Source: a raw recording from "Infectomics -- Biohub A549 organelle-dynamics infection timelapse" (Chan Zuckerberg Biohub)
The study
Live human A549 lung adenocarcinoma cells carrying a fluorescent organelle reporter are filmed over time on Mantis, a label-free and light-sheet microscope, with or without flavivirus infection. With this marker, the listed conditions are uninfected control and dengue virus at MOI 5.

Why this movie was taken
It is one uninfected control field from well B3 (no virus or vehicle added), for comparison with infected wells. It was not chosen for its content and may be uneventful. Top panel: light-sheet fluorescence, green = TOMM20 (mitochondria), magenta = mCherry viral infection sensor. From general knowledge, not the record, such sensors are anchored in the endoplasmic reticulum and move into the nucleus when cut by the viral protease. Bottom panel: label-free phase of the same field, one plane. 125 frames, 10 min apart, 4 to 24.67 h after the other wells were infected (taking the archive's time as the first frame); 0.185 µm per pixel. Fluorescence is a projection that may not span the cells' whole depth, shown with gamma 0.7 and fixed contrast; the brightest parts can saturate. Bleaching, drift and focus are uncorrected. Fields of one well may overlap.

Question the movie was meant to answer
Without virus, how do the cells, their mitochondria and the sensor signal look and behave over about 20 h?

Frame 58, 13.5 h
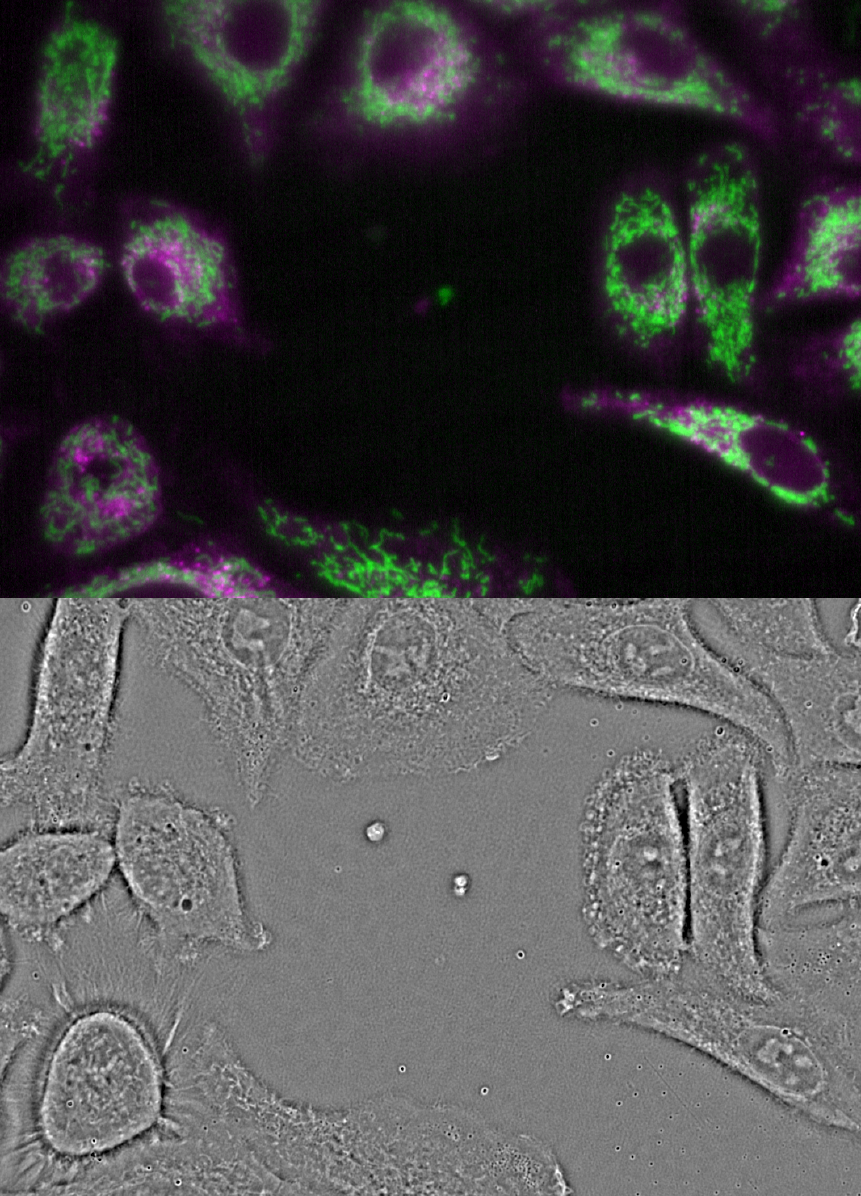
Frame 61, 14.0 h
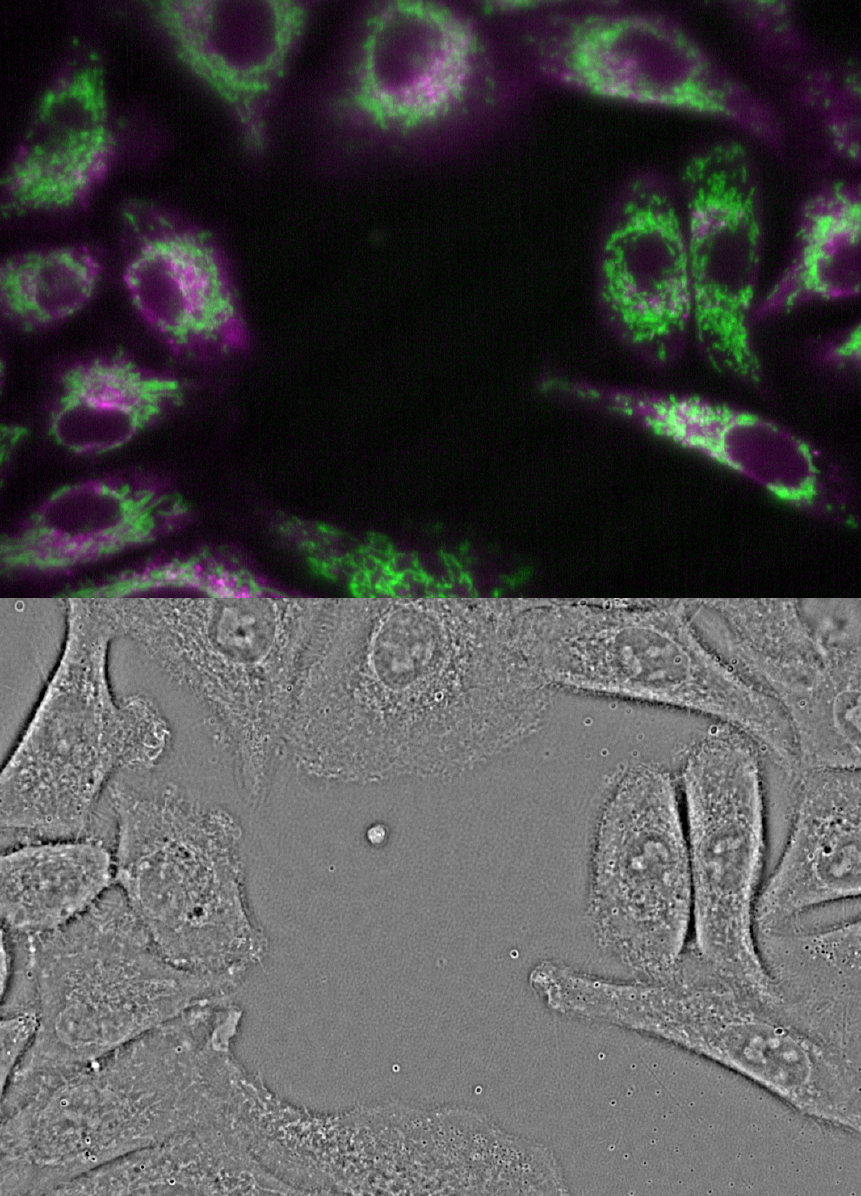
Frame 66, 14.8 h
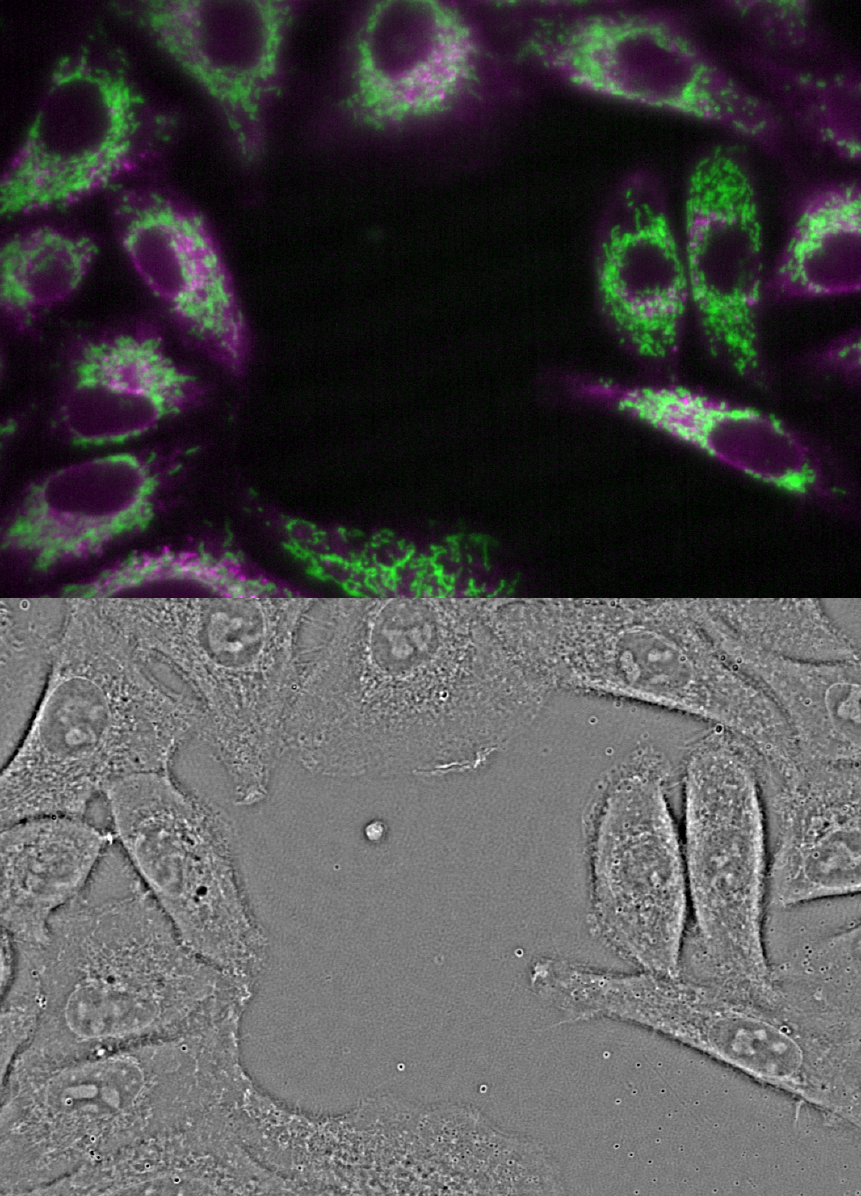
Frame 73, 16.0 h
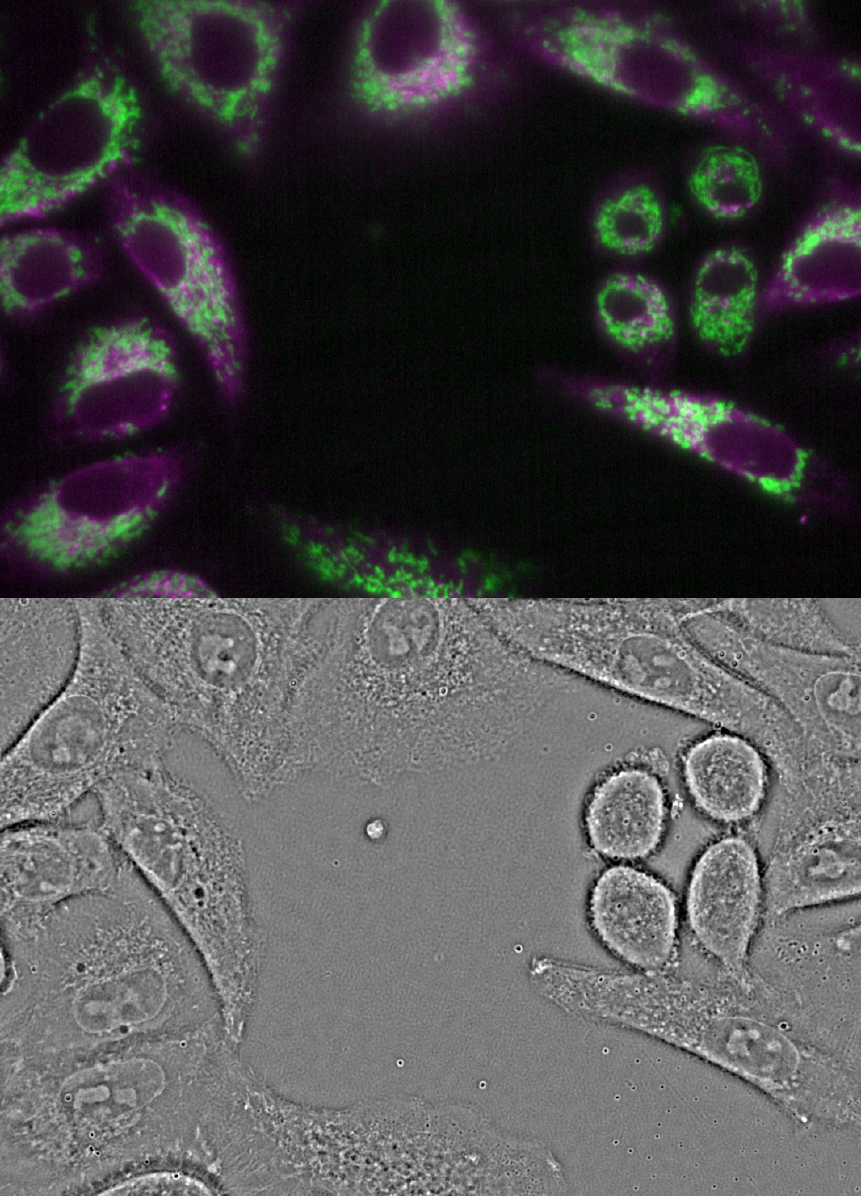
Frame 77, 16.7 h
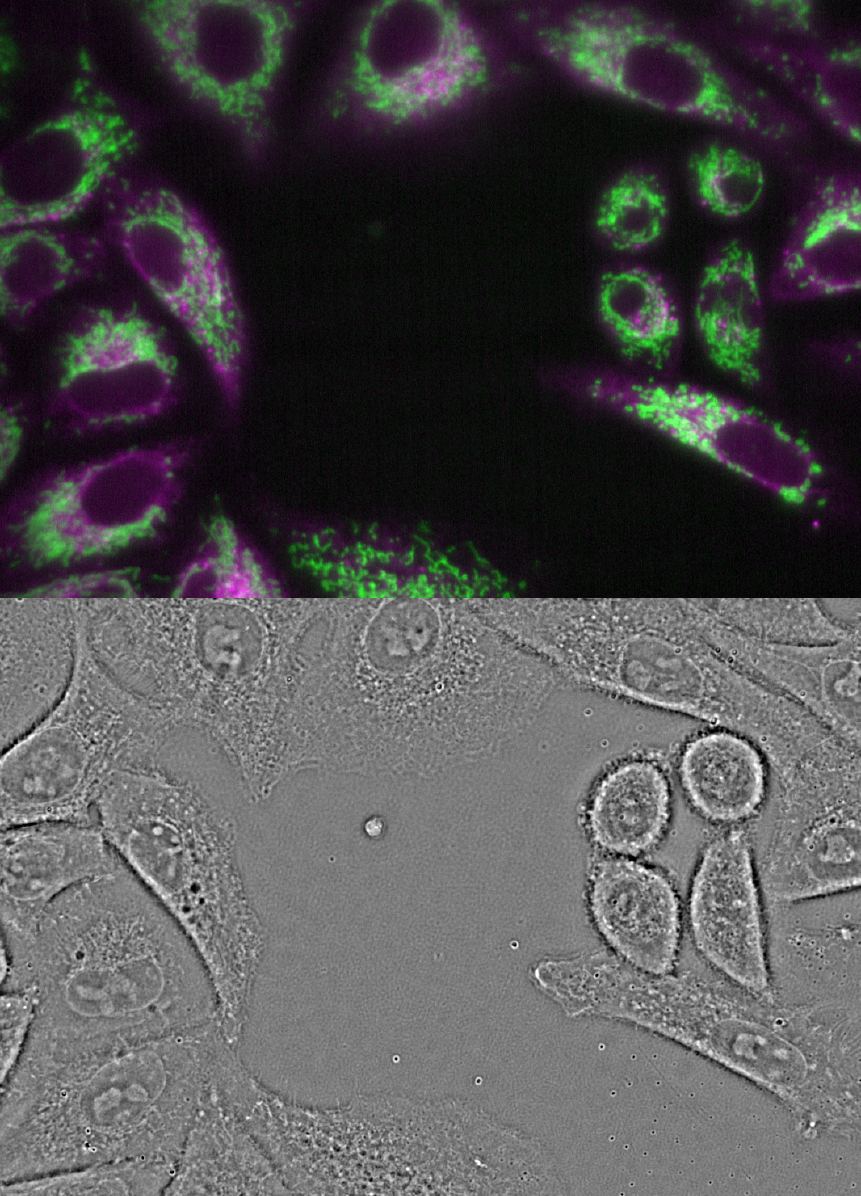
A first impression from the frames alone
Mitochondria become punctate in some uninfected cells while others keep long threads. Frames show the lower-edge cell with branching, outward-fanned threads up to about 13.5 h, then mostly separate grains by 18-24.7 h. The compact four also change from threads and rings at 16-19 h to granular fields by 23-24.7 h. A flat cell at the upper left keeps long threads at the same times. My earlier measurement gave an area-weighted mean object length in the lower-edge cell falling from about 4.8 to 2.5 µm. It is known that fission can follow stress, light dose or cell-cycle stage, and dengue alters mitochondrial shape. A cell-selective drift without virus could therefore be mistaken for an infection effect. The cause is inference; thickening or focus drift could mimic it.

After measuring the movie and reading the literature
Mitochondria turn grainy over time without virus
In all five uninfected films examined (two wells), the thread-like mitochondria of human lung cells came to look shorter and grainier over about 20 hours, so controls drift during filming and infected cells must be compared with controls of the same time; the cause is untested.

What could not be tested comes first: there were no raw z-stacks, no varied light or medium, and no cell-by-cell tracking, so cause and mechanism remain open.

Mitochondria in A549 cells can form branching threads and are cut up by fission in mitosis or under stress. The first reader saw threads become grains in a lower-edge cell and a compact group of four. Both changes are visible. In the lower-edge cell (one cell) a branched net becomes separate grains, and mean object length falls from 2.4-3.6 to 1.7-2.0 µm without loss of local contrast. The compact four are punctate in mitosis at frame 70, then form short rods and rings, and end granular; this was judged by eye.

The change is wider than these cells. In 5 of 5 uninfected movies from two wells, mean length falls 22-29% and the blob-like share rises 24-34%. Fields of a well may overlap, so the firm sample is two wells. Both movies of well B1, recorded as lacking the sensor, drift too, so the sensor is not needed. Fine sharpness is flat or slightly higher late, and blurring, dimming or adding noise to early frames does not reproduce the fall.

Projection could still contribute: threads turned upright in thicker cells look like grains. Summed skeleton length falls in the lower-edge cell, so fission alone is too simple. With contrast matched, the rise sits mainly in the best-contrast fifth, and one resident region shows little change in length.

One cell keeps its threads (the least grainy of eight boxed regions). It entered the view only at about frames 76-82, as expected if imaging light matters. Border and brightness comparisons do not support light consistently, and dim cells in another control still show threads late. Ageing medium is as likely.

The one dengue field opened, in which the sensor is nuclear in most cells by frame 40, changed less: length -8%, blob share +13%. Its lower half barely changed but its upper half did (-13%), and its starting length and sharpness trend differ from controls. A review cites dengue elongating mitochondria; work in A549 found impaired fusion instead. One field cannot decide.

The practical point: here the uninfected baseline moves towards a fragmented look, so infected cells need time-matched controls. The nearest paper opened describes light-driven mitochondrial shape change in fibroblasts. With no source paper, this is a new case of a known kind.

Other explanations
1. Projection and cell geometry: threads tilting upright in rounder or thicker cells, or a projection missing part of the depth, would look like grains. Cannot be tested here. About 20% as the main cause over the fields; likely a contributor in the lower-edge cell, whose mitochondrial area contracts and whose summed length falls. Sparse (main) and crowded (B1_001000) fields both fall (-22%, -29%), which speaks only weakly against crowding.
2. Focus drift, bleaching or noise: under 5% as the main cause. Sharpness flat or up (0 to +9%) in 5 of 5 controls and degradation does not mimic it. Single frames such as 73 are softened.
3. Changed cell mix, as small daughters and newcomers enter: about 10%; per-cell tracking not done. The lower-edge cell itself changed.
4. Mitosis: explains frame 70 in the compact four, not the lower-edge cell, in which no rounding is seen; under 5% for the fields.
5. Sensor: under 5%; both B1 movies, recorded as lacking it, drift equally.
6. Purely cell-selective change, as first worded: about 10%; the field trend speaks against it, although cells differ.
7. Weaker change in the dengue field: well or field sampling about 50%, virus-held threads about 30%, other well differences about 20%. Against a virus effect: its upper half did change (length 3.45 to 3.00 µm, -13%; blob share 0.115 to 0.134), its starting length was lower than controls (3.61 against 3.90-4.30), its late length (3.33) is close to controls (2.90-3.20), and sharpness rose 20%, unlike controls. For it: lower cells stayed at 3.76 to 3.65 µm, and late patch medians were 3.87 µm and 0.123 against 2.91-3.42 µm and 0.139-0.145, with overlapping spread.

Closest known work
Nearest: PMC11853634 (passages opened): imaging light changes mitochondrial shape over imaging time, giving pearl necklaces in fibroblasts with red dyes, and it states that phototoxicity affects mitochondrial dynamics. Same: shape drift in filmed cells. Differs: cell type, dye, phenotype and time scale; light is not proven here. Left as new: the size and consistency of the drift in 5 of 5 uninfected movies of this A549 TOMM20 dataset.
PMC4696832 (opened): A549 with dengue; the viral protease cleaves mitofusins and impairs fusion. It predicts shorter mitochondria with virus; no control drift in the passages read.
PMC8073244 (review, opened): gives both directions, citing Barbier 2017 for elongation through impaired DRP1 fission; Barbier was not opened (search 25 did not find it).
PMC13762018 (opened): mitochondrial size and TOMM20 depend on glucose and medium replacement in HEK293 over 4 days; electron microscopy, other cells.
PMC13116223 (opened): long static A549 culture alters bioenergetics; no mitochondrial shape result in the passages returned.
PMC8870661 (abstract only): near-infrared light focused on A549 nuclei triggers fission within 10 min; different light and dose.

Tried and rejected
Whole-field area-weighted length as the only measure: dense cells merge (8-18 µm), so mean length and blob share were used. Border versus centre as a light test: directions differ among fields, and light may extend past the border. Brightness as a dose proxy: 2 of 5 late control fields positive, 3 near zero. Mean width: 0.92-0.97 to 0.96-0.98 µm in controls, so swelling is at most slight at this resolution. Contrast matching: the effect survives mainly in the top fifth, but isolated grains may themselves have higher contrast, so this test is not clean. Not done: tracking each cell, other late-arriving cells, the other three dengue movies, effect of video compression.

